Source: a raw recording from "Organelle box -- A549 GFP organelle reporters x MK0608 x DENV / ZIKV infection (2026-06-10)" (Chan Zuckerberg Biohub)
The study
Live human A549 lung adenocarcinoma cells, each well carrying one GFP organelle marker and one mCherry virus reporter, are filmed uninfected or infected with dengue or Zika virus, with MK-0608 (an inhibitor of viral genome replication) or its solvent DMSO.

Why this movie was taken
It is one of 16 fields of the Zika virus plus 30 uM MK-0608 condition for this marker; Zika plus DMSO and uninfected wells with either treatment were also filmed. Nobody chose it for what it shows. Top left: GFP-G3BP1, a stress granule marker (maximum projection, which may not span the cells' whole depth). Top right: label-free phase, one plane. Bottom left: mCherry pAL17, a Zika translocation sensor; from general knowledge, not the record, such sensors are anchored in the endoplasmic reticulum and move into the nucleus once cut by the viral protease. Bottom right: merge, GFP green, mCherry magenta. Spinning-disk confocal, 0.352 µm per pixel, gamma 0.7, fixed contrast; the brightest parts can saturate. Four frames, at 0, 6, 12 and 18 h after the first; filming began a few hours after virus was added, dose not given. Cells can move, divide or detach unseen between frames. Bleaching, drift and focus are uncorrected.

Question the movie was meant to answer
In cells given Zika virus and MK-0608, do the distributions of G3BP1 and the sensor change over 18 h, and in which cells?

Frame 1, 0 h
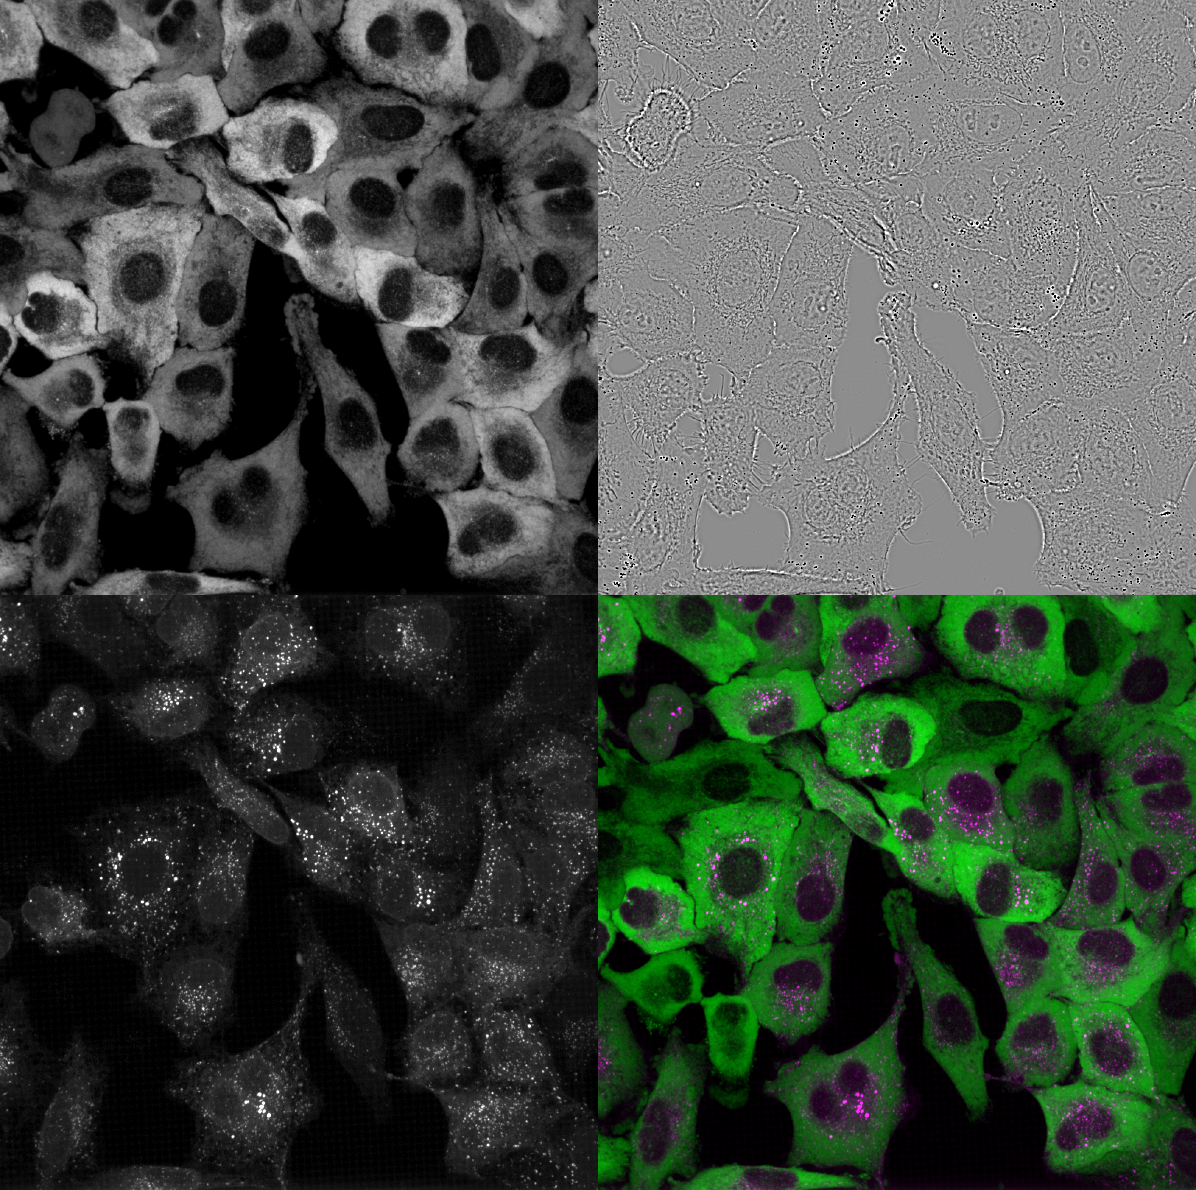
These A549 lung epithelial cells carry two readouts of infection. G3BP1 is a cytosolic RNA-binding protein that, when translation initiation stalls, condenses with the released mRNAs into stress granules; in other work, Zika can suppress this response [PMC6613768]. The sensor should stay tethered to the ER until the viral protease NS2B-NS3 cuts it and its mCherry enters the nucleus. Incoming Zika RNA can be translated directly, but MK-0608, a nucleoside inhibitor of the viral polymerase, should block genome amplification and so keep protease scarce. The movie tests whether any cell escapes that block.

A few hours after virus addition, the cells look unstressed by this marker: G3BP1 is spread through the cytoplasm and largely excluded from nuclei, without obvious large granules. Its level differs between neighbours, probably reflecting expression and cell thickness. Faint perinuclear specks in some cells are too small and weak to call stress granules.

The sensor is mostly in bright perinuclear puncta over a dim haze, and no nucleus is strongly filled. The puncta may be lysosomal or aggregated reporter; they do not show cleavage. Faint nuclear signal in several cells is a baseline, since GFP exclusion makes nuclei stand out in the merge.

The cells are also cycling. In the gapped layer, one rounded, G3BP1-dim cell is in late anaphase or telophase: a cleavage furrow pinches its waist, and each half holds a small mass of chromatin that excludes G3BP1. Infection cannot yet be assigned to any cell.

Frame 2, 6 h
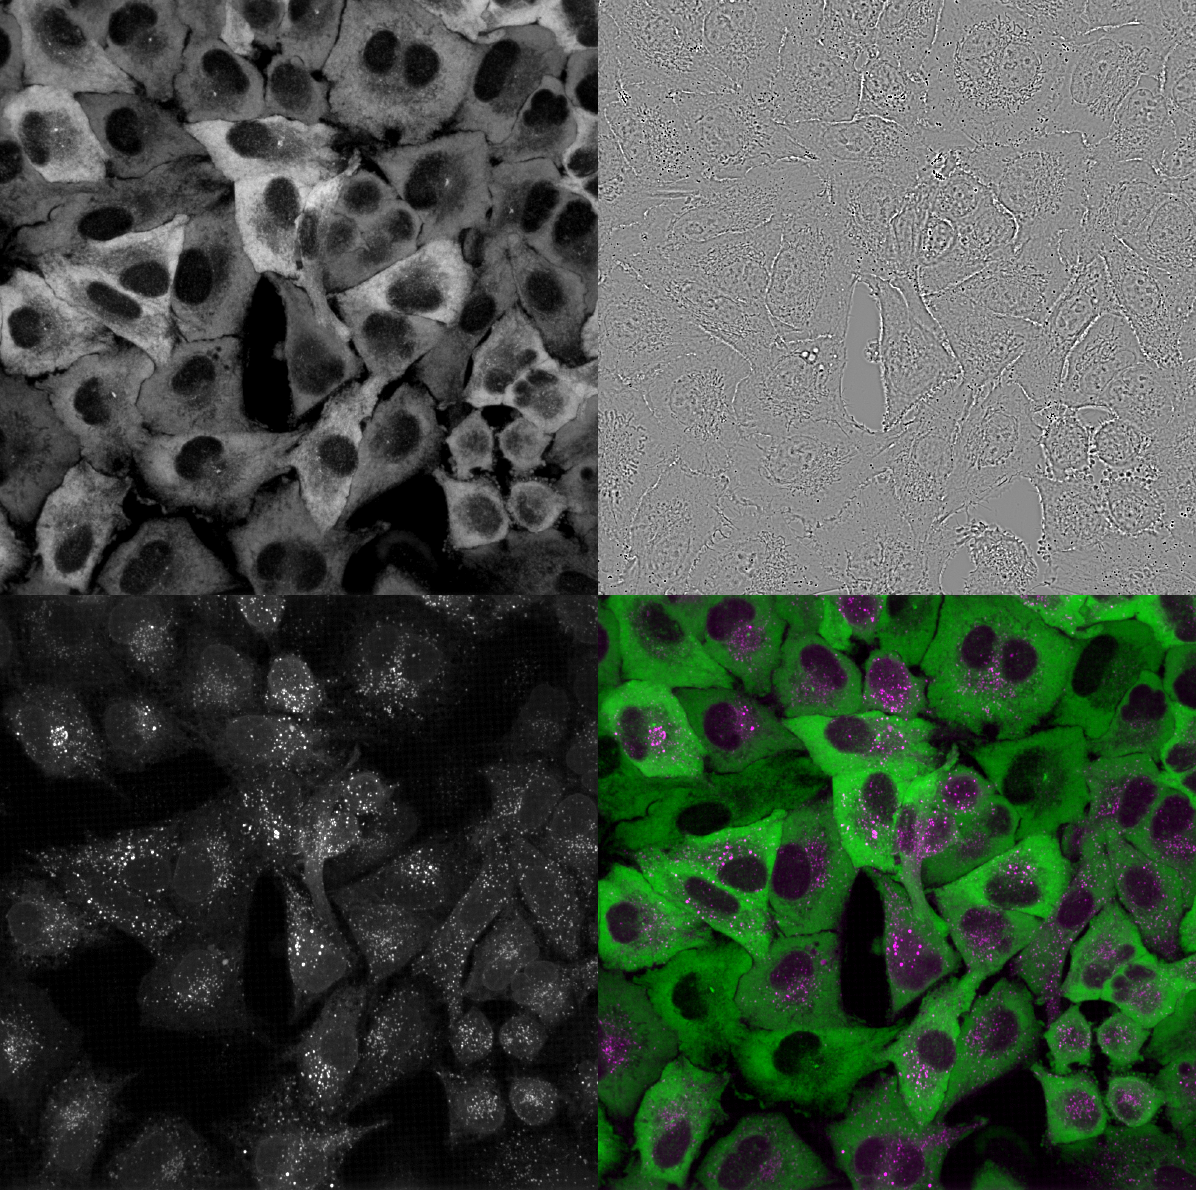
The cells are still migrating and proliferating, with no sign that infection has broken through the MK-0608 block. Over six hours they have spread into most of the central gap, leaving a slit. Four small cells in two close pairs now sit at the layer's lower edge, probably daughters of recent divisions, although no mitotic cell is visible at this time point. The large cell with a ring of sensor puncta may also have divided, since two adjacent cells with similar puncta now occupy its place. The cell that was pinching in two at 0 h can no longer be picked out; its daughters have presumably respread among their neighbours.

G3BP1 remains diffuse and cytoplasmic. A few cells carry one or two sharp specks beside the nucleus; stress granules would usually be more numerous, so these are not convincing evidence of stalled translation.

The sensor remains punctate, and no nucleus has clearly filled above its faint baseline, so protease activity is undetected. That fits blocked replication, but uninfected cells or infection too early to read would look the same.

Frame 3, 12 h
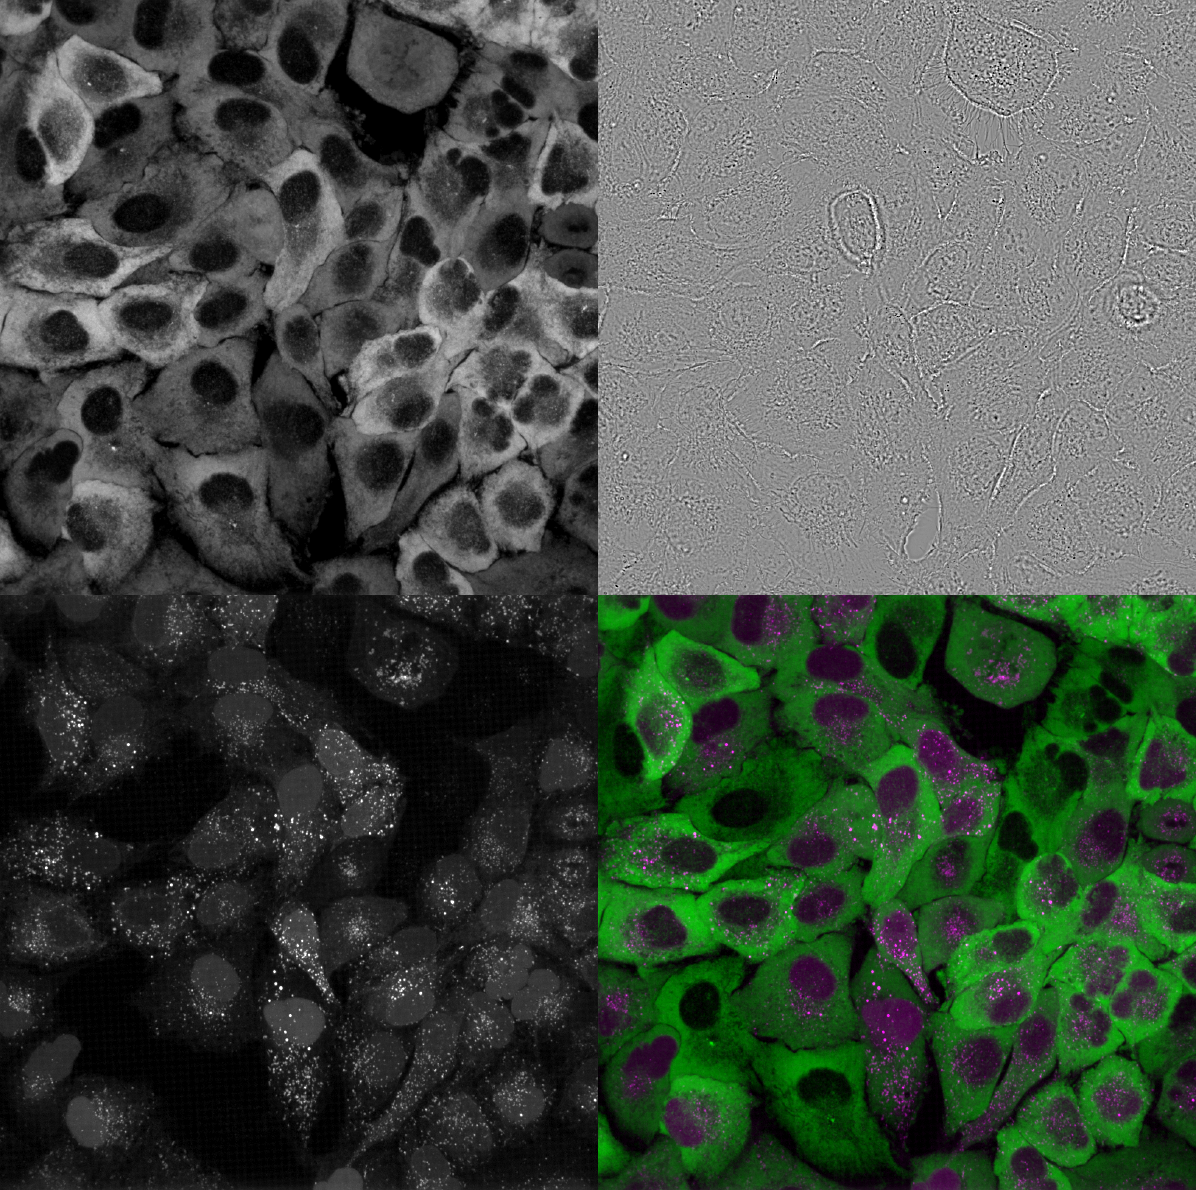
The reporter has begun to accumulate in some nuclei, the first change in the direction expected of viral protease activity. Sensor mCherry now fills several nuclei smoothly above the surrounding cytoplasm, most clearly in an elongated, G3BP1-poor cell near the former central slit, while many neighbours stay near baseline and puncta persist. Across measured nuclei, the typical nuclear-to-surrounding sensor ratio is about 1.5, against about 1.1 at 0 h. In uninfected fields it stays near 1, with or without MK-0608, so neither the drug nor reporter drift readily explains the rise. Protease translated from incoming RNA, or replication escaping MK-0608, could cleave enough sensor to do this.

G3BP1 stays diffuse even where nuclear sensor is clearest, with only isolated specks. Translation is therefore not visibly arrested, although infected cells may also suppress granules.

The layer remains mobile and is dividing: cells have nearly closed the slit, and small cells at its lower edge look larger and better spread. One large cell at the upper edge, in the place of a binucleate cell, has rounded for mitosis, leaving retraction fibres and a gap. It has no nuclear outline, and thin G3BP1-excluding chromatin forms a branched, cross-like plate instead of a single bar, so its spindle is probably multipolar. A G3BP1-dim pair at the side of the layer, each with compact chromatin, looks like two daughters in telophase.

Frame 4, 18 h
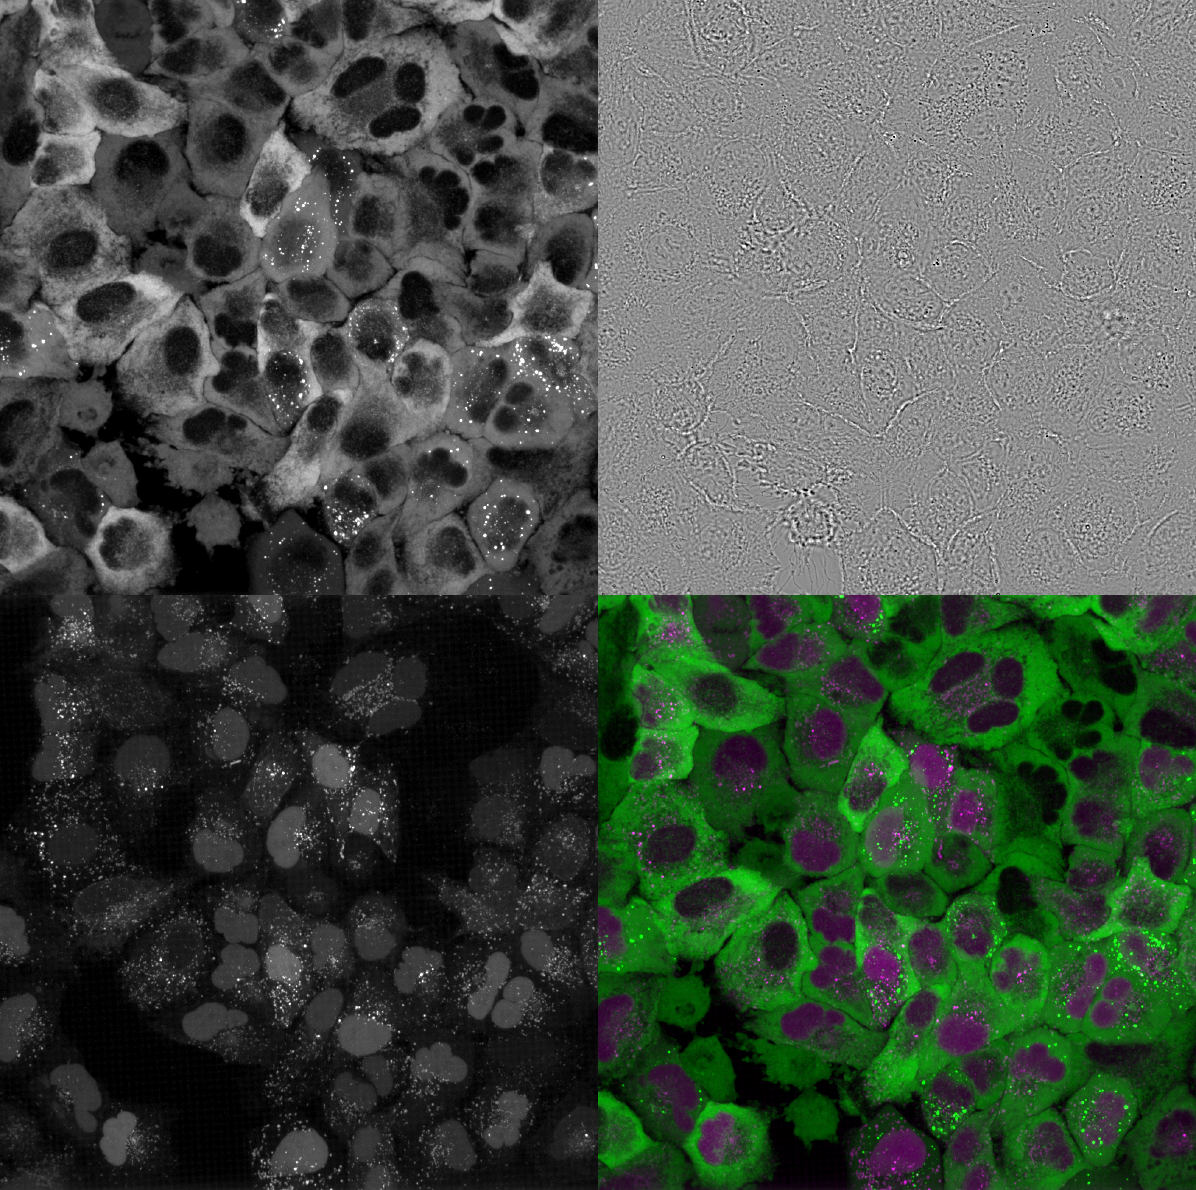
A subset of cells has now condensed part of its G3BP1 into multiple round cytoplasmic granules about 1 µm across, the first clear stress response here. About fifteen carry them, singly or in neighbouring groups, while most cells stay diffuse. Nearly all granule-bearing cells also have sensor-filled nuclei, and the granules coincide with sensor puncta no more than chance, arguing against bleed-through. Nuclear sensor has also spread to more cells, many without granules; the typical nuclear-to-surrounding ratio is now about 2.4.

This pairing makes infection likely in those cells: viral double-stranded RNA could activate PKR and stall translation, or RNase L, which in A549 cells produces small G3BP1 bodies distinct from stress granules [PMC7008361]. Either would suggest some replication despite MK-0608. Drug toxicity alone is a poor explanation, because uninfected cells given MK-0608 keep diffuse G3BP1 and baseline nuclear sensor at this time.

The layer has opened a gap at its lower left, with frayed edges and small, poorly spread cells or fragments that lack a clear nucleus and almost all sensor. Elsewhere division continues: a rounded, G3BP1-dim cell at the upper edge holds a straight metaphase plate. Where the large cell had a branched chromatin plate at 12 h, a well-spread trinucleate cell now lies, the outcome expected if it left a multipolar mitosis without completing cytokinesis.

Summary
These A549 cells report two possible consequences of Zika entry. Viral protease should free the ER-anchored sensor's mCherry to enter nuclei, while stalled translation should condense G3BP1 with mRNA. MK-0608 should limit both by blocking genome amplification.

At 0 and 6 h, cells held G3BP1 diffusely in the cytoplasm and most visible sensor in perinuclear puncta, while they migrated, closed gaps and divided; mitotic cells are visible at 0, 12 and 18 h. By 12 h, several nuclei had filled with sensor while G3BP1 remained diffuse. By 18 h, nuclear sensor was much more widespread, and about fifteen cells had formed multiple G3BP1 granules. In the population, nuclear sensor therefore appeared before granules. That order would fit protease production followed by a PKR or RNase L response, but neither pathway was measured, and cells cannot be followed reliably across six-hour intervals. The layer also reopened at its lower left by 18 h, leaving poorly spread cells or fragments whose cause is unclear.

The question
Yes, both distributions changed. The typical nuclear-to-surrounding sensor ratio was 1.1, 1.2, 1.5 and 2.4 at 0, 6, 12 and 18 h, with cells very unequal. G3BP1 changed only at 18 h, in a minority that nearly all had sensor-filled nuclei; many cells with nuclear sensor kept diffuse G3BP1. In three uninfected fields, one with DMSO and two with MK-0608, the ratio stayed near 1 and G3BP1 stayed diffuse, so reporter drift and drug stress are unlikely causes. A second field of this well repeated the late sensor rise (2.3 at 18 h), with fewer granule-bearing cells. In one Zika plus DMSO field the ratio was already 1.7 at 6 h and reached 5.8, with a few granule-bearing cells at 6 h and many by 12 h. The simplest reading is that MK-0608 delayed and reduced the infection response without abolishing it. Each condition is a single well here and no viral RNA was measured, so whether replication leaked through or incoming genomes made enough protease stays open. In Vero cells this compound lost potency when added later than about 10 h after infection [PMC4862633], so the time of drug addition, not stated here, matters.

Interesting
1. A large upper cell was binucleate at 0 and 6 h, a mitotic cell with a branched chromatin plate lay there at 12 h, and a trinucleate cell at 18 h. Multipolar mitosis with failed cytokinesis is likely if this is one cell (fairly confident). It began binucleate, and an uninfected MK-0608 cell also shows a forked plate, so virus need not be the cause. Imaging every 10 minutes with DNA and centrosome markers would test this.

2. Several cells have lobed or multiple nuclei, conspicuously at 18 h. Uninfected cells have them too, with DMSO or MK-0608 and from the first frame, so instability of this cell line is the simplest cause; whether infection adds to it is uncertain. Blinded nuclear scoring across all four conditions, with viral antigen staining, would settle that.

3. Some cells, including ones with lobed nuclei at 18 h, show almost no sensor anywhere. Similar sensor-dark cells occur in uninfected fields, so they probably express little reporter, and infection there would be missed (fairly confident). Staining for viral NS3 or double-stranded RNA after filming would reveal false negatives.

